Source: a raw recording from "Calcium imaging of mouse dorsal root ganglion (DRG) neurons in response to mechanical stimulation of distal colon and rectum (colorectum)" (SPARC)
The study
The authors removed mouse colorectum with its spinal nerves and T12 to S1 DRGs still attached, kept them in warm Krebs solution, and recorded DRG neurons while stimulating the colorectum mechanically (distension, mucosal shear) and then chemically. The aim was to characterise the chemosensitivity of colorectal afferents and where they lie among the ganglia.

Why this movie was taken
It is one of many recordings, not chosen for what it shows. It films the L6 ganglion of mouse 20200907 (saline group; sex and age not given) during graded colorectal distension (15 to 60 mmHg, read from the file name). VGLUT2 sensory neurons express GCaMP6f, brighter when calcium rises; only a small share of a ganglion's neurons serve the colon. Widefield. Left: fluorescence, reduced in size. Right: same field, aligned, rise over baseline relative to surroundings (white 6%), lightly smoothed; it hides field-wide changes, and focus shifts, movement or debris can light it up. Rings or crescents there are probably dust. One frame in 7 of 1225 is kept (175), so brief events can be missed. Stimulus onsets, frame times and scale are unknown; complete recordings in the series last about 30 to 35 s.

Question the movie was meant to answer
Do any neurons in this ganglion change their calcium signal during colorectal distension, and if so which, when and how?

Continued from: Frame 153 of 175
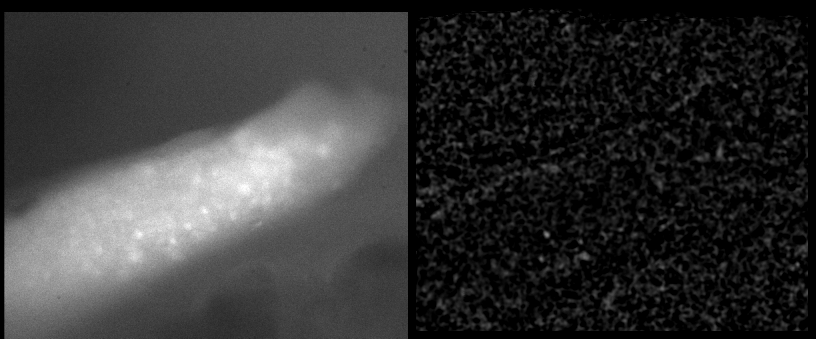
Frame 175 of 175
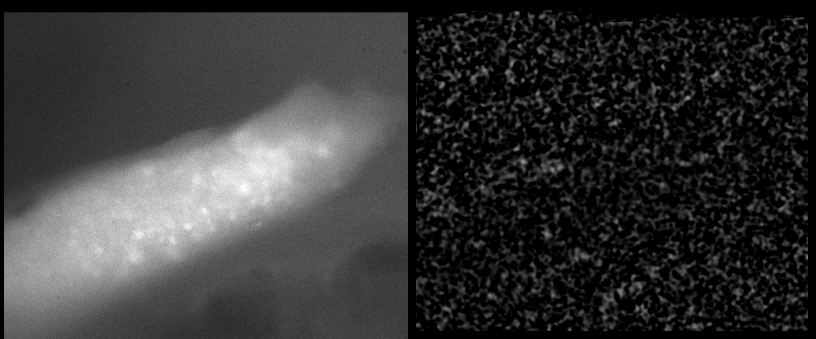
The ganglion ends at rest: no mid-ganglion or wide-end neuron fires again over roughly the last 4 seconds, at the usual recording length. A small gain near the tapered end returns for a few frames around 171, at the place seen at frames 87 and 134, perhaps one neuron firing occasional short bursts. The weak mid-ganglion spots stay unchanged until noise covers them in frame 175, so their loss cannot be read as calcium clearance. The tissue itself barely moves.

Across the movie, a few neurons changed their calcium. The compact neuron rose at about frames 8, 40, 73 and 106, each time as the ganglion shifted, and recovered while it stayed displaced. The soft body beside it rose at the same times and held its signal until the ganglion moved back. The farther soft neuron and the wide-end neuron were strongest later. The first neuron to fire followed no shift and was silent after about frame 50. Most others showed no convincing response, as expected if few serve the colon. The final silence is probably the time after the last pressure step. Stimulus times are inferred from tissue movement and from other recordings, so these neurons are strong, not proven, distension afferents.

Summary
DRG neurons relay gut-wall stretch to the spinal cord; spikes entering their somata raise calcium, which GCaMP6f reports. One frame is about 0.17 to 0.2 s if the recording lasts 30 to 35 s. Most labelled neurons stayed near rest.

The ganglion itself marks the stimulus. It shifted in the same direction at about frames 8, 40, 73 and 106, farther each time, and slid back at about 32, 65, 98 and 130. Each displacement lasted about 24 frames (4 to 5 s), close to the 5 s steps of 15, 30, 45 and 60 mmHg used in earlier work with a similar preparation [PMC6513768]. Two other L6 recordings from this mouse shift at the same frames, and neurons in an L5 recording that does not move rise then too. These are probably the four pressure steps.

What the notes first treated as one repeatedly bursting cell is two. A first neuron fired at frames 3 to 10, 19 to 21 and 24 to 42, without regard to the steps, then fell silent. A second, compact neuron fired at each step: frames 8 to 22, 40 to 50, 74 to 86 and 106 to 118.

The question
Largely answered, with stimulus times inferred. The compact neuron is the best candidate distension afferent. It rose at all four steps (about 13, 6, 12 and 14% over its surroundings) and recovered within each, so it has a low threshold and adapts, but its response does not climb with pressure. The soft body beside it rose at each step, held about 2 to 4%, and fell a few frames after each return, like a slowly adapting afferent; some focus effect is possible. The farther soft neuron did not answer the first step, rose late in the second, and was strong in the third (to 7%) and fourth (8%), ending near the third release and before the fourth. That suits a high-threshold afferent. The wide-end neuron rose weakly and briefly at the first three steps and to about 5% throughout the fourth, clearing after release. The first neuron's firing was probably spontaneous. Tapered-end spots mostly followed movement, focus or bleaching.

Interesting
1. Adjacent somata read the same steps differently: one transiently, one for as long as pressure was held, one late. Their endings may differ in wall layer or transduction. Fairly sure of the time courses, unsure of the cause. Signals passing between neighbours through satellite glia are less likely: coupling of neurons to neighbouring glia was absent in young adult mouse DRG [PMC9916822], and glia did not respond in time with neurons in naive mice [PMC11024818]. Test: longer steps with retrograde tracing from the colon, then endings traced in the wall.

2. The compact neuron's second response was about half the others, although pressure should have doubled. Incomplete recovery, gut relaxation or a focus change at that step could explain it. Sure of the size, unsure why. Test: repeat the steps in random order with longer rests, refocusing between them.

3. The first neuron fired before the first step, peaked just after its release and stayed silent through the last three. It may be spontaneously active, or serve another organ. Moderately sure it does not code distension. Test: record without stimulation, then apply repeated steps to see whether its timing ever follows them.

